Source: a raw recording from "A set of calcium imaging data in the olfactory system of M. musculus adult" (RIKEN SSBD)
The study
The collection holds in vivo two-photon GCaMP recordings from sensory neurons, their axon terminals in olfactory bulb glomeruli, and mitral/tufted cells, made to compare activity during nasal airflow and during odors at several dilutions.

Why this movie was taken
It is one trial of a concentration series (valeraldehyde, benzaldehyde, blank) in a living, tracheotomized mouse with artificial sniffing, one cycle per 0.6 s (inferred). The odor is benzaldehyde 1:100 (inferred from the file label). GCaMP3 (brighter when calcium rises) is in mitral/tufted cells, probably dendrites in glomeruli (inferred); no structure is labelled. Both panels show the same 509 x 24 µm strip, 0.66 µm per pixel. Top: gray fluorescence, fixed contrast, lightly smoothed. Bottom: dF/F against the 48-53 s mean, 4 µm blur: black no change, red +30%, yellow +80%, white +150% or more, blue -25%, cyan -50%. 207 frames, 0.106 s apart, each the mean of 3 scans, cover 48.0-69.8 s of a 73 s recording. Stimulus times are not recorded; onset at about 55 s is inferred from other sampled trials, and offset is unknown. There is no breathing trace and no motion or bleaching correction, so movement or focus drift can also change the colours.

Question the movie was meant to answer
Does the calcium signal along the strip change around the presumed odor period, and if so where, when and in which direction?

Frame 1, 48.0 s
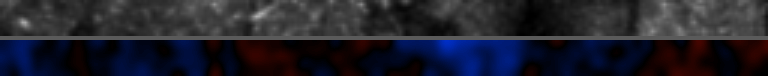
Mitral and tufted cells, the output neurons of the olfactory bulb, are at rest before the odor, with calcium fluctuating modestly along the strip. Each cell typically sends one apical dendrite into a single glomerulus, where sensory axons expressing the same odorant receptor release glutamate onto its tuft. Depolarization opens calcium channels, and GCaMP3 brightens as calcium rises; periglomerular and granule cell inhibition can pull it down. In other work, airflow alone can drive sensory neurons, partly through mechanosensitivity (PMC7378796), so the artificial sniffs may pace these cells without odor. The trial asks which glomeruli benzaldehyde excites or suppresses above that airflow-driven activity.

The grainy GCaMP3 neuropil, interrupted by dim gaps, fits dendritic tufts separated by vessels or unlabelled tissue, though glomerular borders are not marked. A stretch roughly 65 µm long just past mid-strip, about the width of a glomerulus, sits about 11%, and in places 18%, below its own 48-53 s mean. Most of the first half is only a few percent low, while the tissue around an oblique bright process and the far end are slightly above their means. This tuft region is probably in a trough of sniff-linked or spontaneous activity; because the drop is relative to the baseline mean, it does not by itself show inhibition, and focus drift could mimic it.

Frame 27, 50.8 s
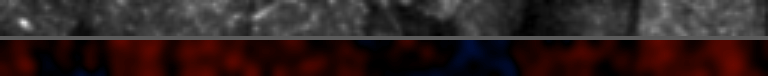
Mitral and tufted cells pulse with the artificial sniffs before any odor, rising and falling about every 0.6 s. The stretch just past mid-strip makes the largest pulses, from about 12% below its GCaMP3 mean to 13% above, with peaks near 48.3, 48.9 and 49.5 s and troughs between, and it is now coming off a weaker one. Its first dip was therefore one sniff's trough rather than inhibition. The patch in the first half swings by 5-8% in near step with it; the tissue around the oblique process peaks about 0.1 s later, and the far end, which reached 14% at 48.3 s, is less regular.

Airflow-driven glutamate release is the likely pacemaker, with each glomerulus's receptor input and local inhibition setting the size and delay of its pulse. In other work, sensory axons lock to inhalation and mitral and tufted cells lock with differing timing (PMC7378796). A blank trial from the same series shows the same rhythm, so odor is not needed for it. The bright spot and oblique process stay in place, arguing against sideways drift, though small focus changes remain possible. An odor response must outlast or exceed these swings of roughly 15%.

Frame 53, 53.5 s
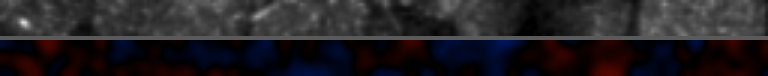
Mitral and tufted cells keep pulsing once per sniff before the presumed odor, and the dendritic region just past mid-strip again pulses most strongly. Its GCaMP3 signal peaks near 51.4, 51.9, 52.5 and 53.1 s, at 6-15% above its mean, and drops 5-8% below it between peaks, so 53.5 s catches it leaving a trough. The patch in the first half keeps the same beat at 5-9%. The near end and the stretch before the thin dark line follow by only a few percent, and the far end stays mostly a few percent low.

The sharing of one pulse across a patch about 60 µm wide suggests that its tufts receive common receptor input, probably airflow-driven, with local inhibition helping to end each rise. Its troughs are shallower than at 51.1 s, so the region's resting level is drifting slightly upward. The unequal size of the pulses argues against a brightness change common to the strip, and the bright spot and oblique process hold position. These pre-odor pulses warn against calling a similar later one benzaldehyde-evoked.

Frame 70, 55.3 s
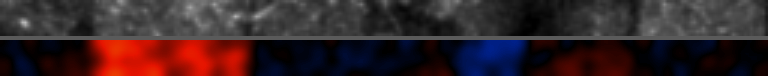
Mitral and tufted cell dendrites in one patch of the first half of the strip have abruptly gained calcium, the first change clearly larger than the resting pulses. GCaMP3 there was slightly below its mean at 55.2 s but is about 25% above, and up to 40% in places, at 55.3 s, across roughly 100 µm; its ordinary sniff pulses, most recently near 53.7, 54.3 and 54.9 s, reached only 8-11%. The rise stops sharply at the dim gap on one side and near the base of the oblique process on the other, as expected if one glomerulus's tufts share receptor input. Its timing fits a first benzaldehyde-laden sniff releasing glutamate from sensory axons, though the stimulus was not recorded. The blank trial has no such jump at this time.

The region just past mid-strip is about 8-10% low at 55.2 and 55.3 s, the depth and timing of its usual trough after a normal peak at 54.8 s, so inhibition is not yet distinguishable. The far end's 11% rise at 54.9 s has already faded. Neighbouring tissue stays near baseline and structures hold position, making movement an unlikely cause of the strong rise.

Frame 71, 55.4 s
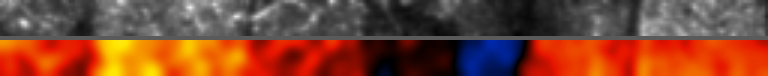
Mitral and tufted cells along most of the strip now gain calcium together, so the response is no longer confined to one patch. Within about 0.1 s, the leading patch climbs from about 25% to about 60% above its GCaMP3 mean. The near end and the far stretch on both sides of its thin dark line go from near baseline to about 35-40%, and the tissue around the oblique process to about 20-25%. This exceeds the resting pulses and fits broad recruitment by a strong benzaldehyde-laden sniff. The first patch probably leads because its receptors are more sensitive, so its sensory axons release glutamate sooner; in a trial of this series with 81-fold less benzaldehyde, it is also the first and strongest responder. Tufted-cell excitation between glomeruli could also contribute.

A roughly 40 µm region just past mid-strip instead stays about 11% low, and the dim tissue before it barely changes. The dip is no deeper than earlier troughs, but by its 0.6 s beat this region should already be rising towards a peak, so it seems to be missing a sniff pulse. That selectivity argues against a uniform brightness or focus shift, though a local one remains possible. Its cells may be held down by periglomerular inhibition or lose their airflow drive.

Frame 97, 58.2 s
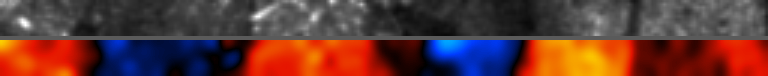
Mitral and tufted cells now split into regions with distinct time courses, and large sniff pulses ride on most of them. The responding regions peak between 55.8 and 56.7 s, at about 100-130% above their GCaMP3 means. The leading patch then decays almost smoothly, to about 50% at 56.4 s, 10% at 57.2 s and below its mean from 57.6 s. The far end holds about 120% until 56.7 s and then falls in steps. The other three regions pulse every 0.6 s: the near end fades from about 98% to 60%, the stretch before the thin dark line returns to about 95% on each beat, and the oblique-process region swings between about 50% and 110%, then lower, following its neighbours by roughly 0.1 s. At 58.2 s they are between pulses. The different decays on the two sides of the dark line suggest separate glomeruli.

Receptor adaptation and GABA release from periglomerular cells probably truncate the early patch, while sniff-locked glutamate release sustains the others.

The region past mid-strip stays about 15-20% low on average, and down to 40% in its upper part, without a single sniff pulse and over about 55 µm. Losing its rhythm for nearly 3 s sets this apart from earlier troughs and favours genuine suppression, probably lateral inhibition, though local focus drift remains possible.

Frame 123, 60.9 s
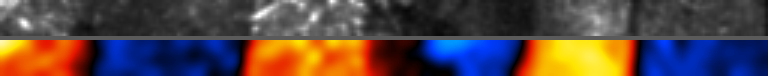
Mitral and tufted cells have sorted into pulsing, transient and suppressed groups about 5 s after the presumed odor onset. The near end, the oblique-process region and the stretch before the thin dark line gain calcium on every 0.6 s sniff, swinging between roughly 25-50%, 20-60% and 50-90% above their GCaMP3 means. The oblique-process region peaks about 0.1 s after the other two on each beat. Its pulses are as large as those of the stretch before the line, so weak drive is an unlikely reason for the lag; it lagged similarly before the odor, so its receptor input or local circuit probably just responds later in the sniff.

The far end declines, from modestly raised through its mean at 59.2 s to 10-15% below it from 59.9 s, joining the leading patch, and both have lost their sniff pulses. Receptor adaptation could end their drive; inhibition may add the undershoot. The sharp split at the dark line supports separate glomeruli.

The region past mid-strip remains about 20% low on average, and up to 40% in its upper part, with no pulses, strengthening the case for suppression. Steady structures argue against sideways movement, but bleaching or focus drift could contribute to the small undershoots.

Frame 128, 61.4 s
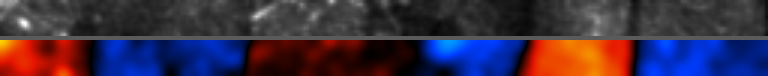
Mitral and tufted cells in the oblique-process region have missed a sniff pulse for the first time since the odor response began. GCaMP3 there falls steadily from about 55% above its mean at 60.9 s to about 8%, although its next peak was due near now. The near end and the stretch before the thin dark line also fall, then make a small early pulse, peaking at 61.3 s only about 0.5 s after the last, at roughly 35% and 57% where the previous beat reached 49% and 84%.

A weakening drive fits both changes, and the presumed odor may be ending: in the other odor trials of this series, which used weaker odors, the strong excitation collapses between about 61 and 62 s. Residual benzaldehyde could then sustain only the more strongly driven regions, while inhibition could help silence the oblique-process cells. No stimulus time is recorded, and one missed beat does not show that their response has ended.

The region past mid-strip stays about 20% low on average, and the leading patch and far end remain 14-18% undershot, with none following these pulses. Suppression therefore does not track the shared fall, and structures hold position, arguing against a brightness or movement effect.

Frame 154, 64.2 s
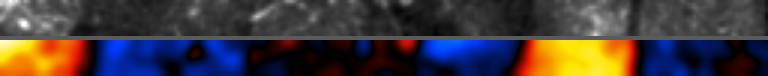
Mitral and tufted cells in the near end and the stretch before the thin dark line keep firing on every sniff, but at a changed moment of the cycle. After two shortened intervals their GCaMP3 pulses peak near 61.8, 62.3, 63.0, 63.6 and 64.2 s, about 0.25 s earlier in the 0.6 s cycle than during the preceding seconds, and recover from 36% and 59% to about 60-70% and 75-78% above their means. The airflow rhythm stays steady in the blank trial, so a change in when odor reaches the receptors is a likely cause. Probably benzaldehyde left in the nose or tubing is now released at another stage of airflow; a shift in the pump's timing cannot be excluded without a breathing trace.

The oblique-process region makes one 20% pulse at 62.4 s, then follows with peaks of only 6-10%, as if its drive has nearly gone.

The far end recovers from 18% low to about 5% low at its latest peak, pulsing weakly again, which weakens bleaching as the cause of its undershoot. The farther part of the region past mid-strip also begins to recover, from 18% low to a brief 7% low at 64.0 s, between its neighbour's pulses. Its nearer part and the leading patch stay low.

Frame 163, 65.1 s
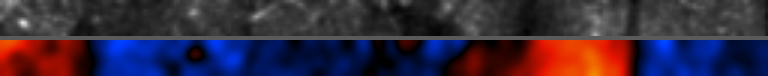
Mitral and tufted cells in the two active regions keep following the sniff rhythm. GCaMP3 in the near end and the stretch before the thin dark line falls from about 55% and 75% above its mean at 64.2 s to about 23% and 35% at 64.5 s, regains about 54% and 70% by 64.7-64.8 s, then falls to about 20% and 36% at 65.1 s. This 0.6 s cycle matches one artificial sniff, so glutamate release probably still pulses with airflow. The oblique-process region and far end show smaller swings almost in step, at or below their means, as expected if their drive is weak.

The farther part of the region past mid-strip instead rises as the others fall: it is only 5% low at 64.5 s, dips again, and reaches about 5-12% above its mean by 65.1 s, over about 50 µm. These are its first clear pulses since the odor began, and they return at nearly the same stage of the sniff as before it. It is the active regions that now fire earlier, so clean airflow input regained as inhibition lifts fits best. The opposition also argues against a shared brightness change. The part nearer mid-strip stays low, as does the leading patch, which barely cycles.

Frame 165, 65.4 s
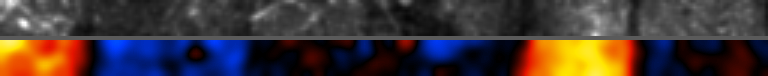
Mitral and tufted cells in the two active regions fire up again on the next sniff, about 0.6 s after their last peak. GCaMP3 in the near end and the stretch before the thin dark line climbs from about 20% and 36% above its mean to about 47% and 70%, mostly within the first 0.1 s, then slows. The oblique-process region and far end change little at first, then rise from 5-10% low to around their means. Weaker receptor input reaching threshold later in the sniff could explain this lag. Both regions already lagged by about 0.1 s in their airflow pulses before the odor, however, so part of the delay probably belongs to their own input or circuit.

The farther part of the region past mid-strip again runs opposite, slipping from about 5% above its mean to just below it, while its nearer part stays low. Its rise was one pulse of a beat, following others at 64.0 and 64.5 s. An offset sniff input explains such regular alternation most simply; lateral inhibition recruited by the active glomeruli could sharpen it. The leading patch stays about 14% low without cycling, so it probably receives little drive or remains inhibited.

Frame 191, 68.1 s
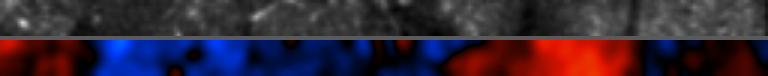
Mitral and tufted cells at the far end are regaining sniff-driven calcium beat by beat. Their GCaMP3 pulses grow from about 1% above the mean at 65.4 s to 11% at 66.0, 21% at 66.6 and about 23% at 67.2 and 67.8 s, across about 70 µm, falling back near the mean between beats and again at 68.1 s. The later pulses exceed this region's largest pre-odor rise of 14%. Recovery from receptor adaptation or from inhibition would produce such steady growth, and residual odor may supply the drive.

The near end and the stretch before the thin dark line also pulse every 0.6 s. The near end's peaks shrink from about 45% to 35% and its troughs deepen to about 10%, so its drive is fading slowly, whereas the other stretch holds peaks near 70% with troughs around 30-40%.

The farther part of the region past mid-strip keeps its own beat about 0.25 s away from theirs, though unevenly: it drops 14% below its mean at 66.6 s, then peaks near 10% at 67.0, 67.5 and 68.1 s. Inhibition or an unreliable airflow input could explain the lost pulse. Its nearer part and the leading patch stay low.

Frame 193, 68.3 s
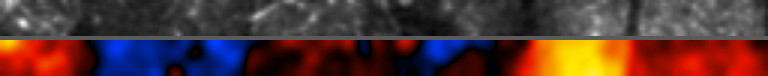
Mitral and tufted cells along much of the strip are driven upward together again, in the staggered order seen at 65.4 s. The stretch before the thin dark line leads, its GCaMP3 signal rising from roughly 30% to 50% and then 70% above its mean in about 0.2 s, with the near end climbing less steeply, from under 10% to about 30%. The far end and oblique-process region barely change in the first 0.1 s, then jump to about 20% and 7% above their means.

The repeated lag, about 3 s or five sniffs later, strengthens the case that a sniff's glutamate release reaches or excites these glomeruli later, though 0.1 s sampling and GCaMP3's slow kinetics limit its precision. The near end's peak is lower than the 35-45% of the preceding sniffs, in line with slowly fading drive.

The farther part of the region past mid-strip slips from about 10% high to its mean, again out of step with the active stretch. Its nearer part and the leading patch stay low, so this pulse does not overcome their probable inhibition or lack of input.

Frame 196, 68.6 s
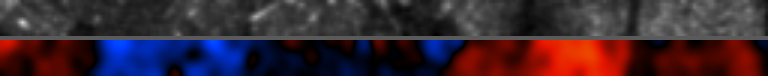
Mitral and tufted cells in the active regions are dropping back between sniffs, probably because glutamate release has paused while calcium is cleared and inhibition helps. GCaMP3 in the near end falls from about 30% above its mean to under 10%, and in the stretch before the thin dark line from about 70% to 30%. The far end keeps rising, to about 27% at 68.4 s, before falling to about 9%, so its late rise is matched by a late fall, supporting a phase delay. The oblique-process region rose late too, but its pulse is small and ends just below its mean, as expected if its drive is now weak and brief.

The farther part of the region past mid-strip climbs to about 11% above its mean, and 15-17% in places, over roughly 50 µm, about half a second after its last high. Rising beside a falling neighbour, it is unlikely to be spillover light. Its beat still falls at nearly the stage of the sniff it had before the odor, favouring an airflow-timed input, with release from lateral inhibition possibly adding to it. Its nearer part and the leading patch stay low.

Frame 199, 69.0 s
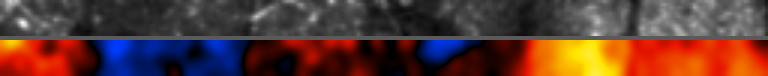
Mitral and tufted cells fire up again on the next sniff, and this time the far end joins strongly. The stretch before the thin dark line starts first: its GCaMP3 signal edges up by 68.7 s, jumps to about 60% above its mean by 68.8 s, then slows near 70%. The near end turns up by 68.8 s, reaching about 30%. The far end sinks to its mean at 68.7 s and makes its main jump last, to about 38%, with the oblique-process region rising late too, to roughly 10%.

This repeats the stagger about 0.6 s after the last peak, strengthening sniff pacing with a later phase in those two regions. The far end now clearly exceeds the resting swings, so its glomerulus has probably regained drive or lost inhibition; lingering benzaldehyde could be that drive, but the movie does not report it.

The farther part of the region past mid-strip peaks at about 15%, and 20% in places, at 68.7 s and fades as the others rise, again out of step. Its nearer part and the leading patch stay low, arguing against a shared brightness change.

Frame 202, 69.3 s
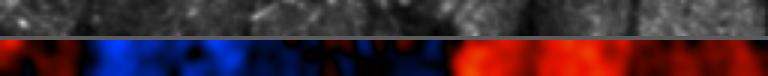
Mitral and tufted cells in the farther part of the region past mid-strip now make their largest calcium rise so far, while the other sniff-driven regions fall. GCaMP3 there creeps from near its mean to about 6% above by 69.1 s, then accelerates through roughly 16% to about 28%, and 40% in places, at 69.3 s, over about 45 µm with a sharp nearer edge. Meanwhile the stretch before the thin dark line drops from about 70% to 30%, the near end and far end to roughly 10%, and the oblique-process region to just below its mean.

This comes about 0.6 s after its last high, so these tufts are sniff-paced too. They peak at nearly the same stage of the cycle as before the odor, whereas their neighbours now peak about 0.25 s earlier than they did. Having been suppressed for most of the odor period, they now exceed their pre-odor pulses of up to 15%, which fits fading or rebounding inhibition plus airflow-timed sensory input; one sniff cannot separate these. Their neighbours' fall argues against a shared focus change, though a local one remains possible. The adjoining nearer part only moves towards its mean, and the leading patch stays low.

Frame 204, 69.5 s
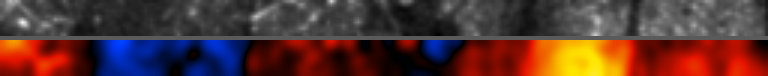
Mitral and tufted cells in the sniff-driven regions fire up once more, about 0.6 s after their last rise, while the farther part of the region past mid-strip drops out. The stretch before the thin dark line leads: its GCaMP3 signal climbs from about 30% above its mean to about 42% by 69.4 s, then to about 65%. The near end hardly changes until its jump to about 26% at 69.5 s, when the oblique-process region reaches about 10%. The far end first sinks towards its mean, then rises to roughly 20%.

The farther part falls from about 28% to 14%, so its large rise was brief and cyclic, favouring sniff pacing over lasting rebound. Lateral inhibition from its rising neighbour may help end it, but its pre-odor pulses ended as quickly without strongly active neighbours, so inhibition is not required. The leading patch stays about 12% low, and nearly 20% in places, as does a spot in the nearer part, so this pulse leaves their probable suppression intact.

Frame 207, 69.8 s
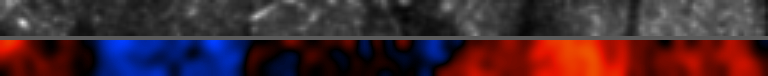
Mitral and tufted cells in the sniff-driven regions finish another pulse, and each region again keeps its own timing. In the stretch before the thin dark line, GCaMP3 is highest at 69.5 s, at about 65% above its mean, and falls to about 33%. The near end holds near 28% until 69.6 s, then drops to about 11%. The far end climbs to about 34% at 69.6 s before fading to 16%, and the oblique-process region returns near its mean. Glutamate release has probably paused while calcium clears.

The farther part of the region past mid-strip sinks towards its mean, then rises to about 14% at 69.8 s, roughly 0.5 s after its previous rise, strengthening sniff pacing at its original airflow phase. The leading patch stays about 14% low.

The recording closes with sustained excitation, brief excitation followed by undershoot, and suppression giving way to rhythmic activity in different regions. Excitation ends near 61-62 s in the weaker-odor trials, so the pulsing here is probably kept up by residual benzaldehyde, although no stimulus time confirms this. The same patch also undershoots after excitation with weaker benzaldehyde but not in the blank, so focus drift or bleaching alone is an unlikely cause of its low.

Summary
Mitral and tufted cells relay odor from the bulb. Sensory axons release glutamate onto their dendritic tufts, calcium enters and GCaMP3 brightens, while local inhibitory cells oppose this. From 48 to 55.2 s every region pulsed about once per 0.6 s sniff, by up to 15%, as in a blank trial, so airflow probably paces them. At 55.3 s one patch in the first half of the strip rose about 25%; by 55.4 s most of the strip had joined, and regions peaked at about 100-130% between 55.8 and 56.7 s. The leading patch fell below its mean from 57.6 s and stayed there. The far end fell below its mean at 59.2 s and lost its pulses, then regained them from about 66 s. The near end and the stretch before the thin dark line pulsed to 69.8 s, from about 61.8 s peaking 0.25 s earlier in the sniff. The oblique-process region pulsed strongly until 61 s and weakly after. A region just past mid-strip lost its pulses and stayed about 15-20% low until about 63 s; its farther part then pulsed again near its pre-odor phase.

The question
Yes, for when, where and direction; the odor as cause is likely but not proven. The leading patch rises at 55.3 s, and at 55.4 s the near end, oblique-process region and both sides of the dark line follow, far beyond any pre-odor pulse. The region past mid-strip goes the other way, staying low and missing its sniff pulses for about 8 s. A blank trial gives only weak rises, below about 30%, from about 55.5 to 61 s, so airflow or valve effects cannot explain most of the change. In trials with weaker odors strong excitation ends at about 61-62 s, so offset probably lies there and later activity may be residual odor. These are single trials without stimulus times or a breathing trace. Sideways drift is below 0.5 µm; focus drift was not excluded, but it would not alternate between neighbouring regions every sniff.

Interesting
1. The leading patch responds first, then collapses within about 2 s and stays about 14% low. With 81-fold less benzaldehyde it is again first, but stays excited until about 61 s, so stronger odor seems to shorten its response. In other work, sensitive glomeruli often respond less at high concentration, which inhibition can explain (PMC11908152); receptor adaptation is an alternative. Confidence is high for the time course, low for the cause. Imaging its sensory axons across dilutions, with and without GABA blockers, would separate these.

2. The farther part of the region past mid-strip loses its rhythm during the odor, then regains it, reaching about 28% at 69.3 s. It is also suppressed at the two weaker benzaldehyde dilutions, but there its pulses return at about 62 s, some 2-3 s sooner. Lateral inhibition that lasts while residual odor excites its neighbours would fit. Confidence is moderate for the timing and low for the mechanism. Silencing the neighbouring glomerulus would test this.

3. After about 61.5 s the active regions peak 0.25 s earlier in the sniff, while the farther part keeps nearly its old phase; the blank's rhythm stays steady. Odor stored in the nose or tubing may be released at another stage of airflow. Confidence is moderate for the shift and low for the cause. The smaller lags of the far end and oblique-process region were already present before the odor, so weak drive need not explain them. Recording airflow and odor concentration at the nostril would test this.

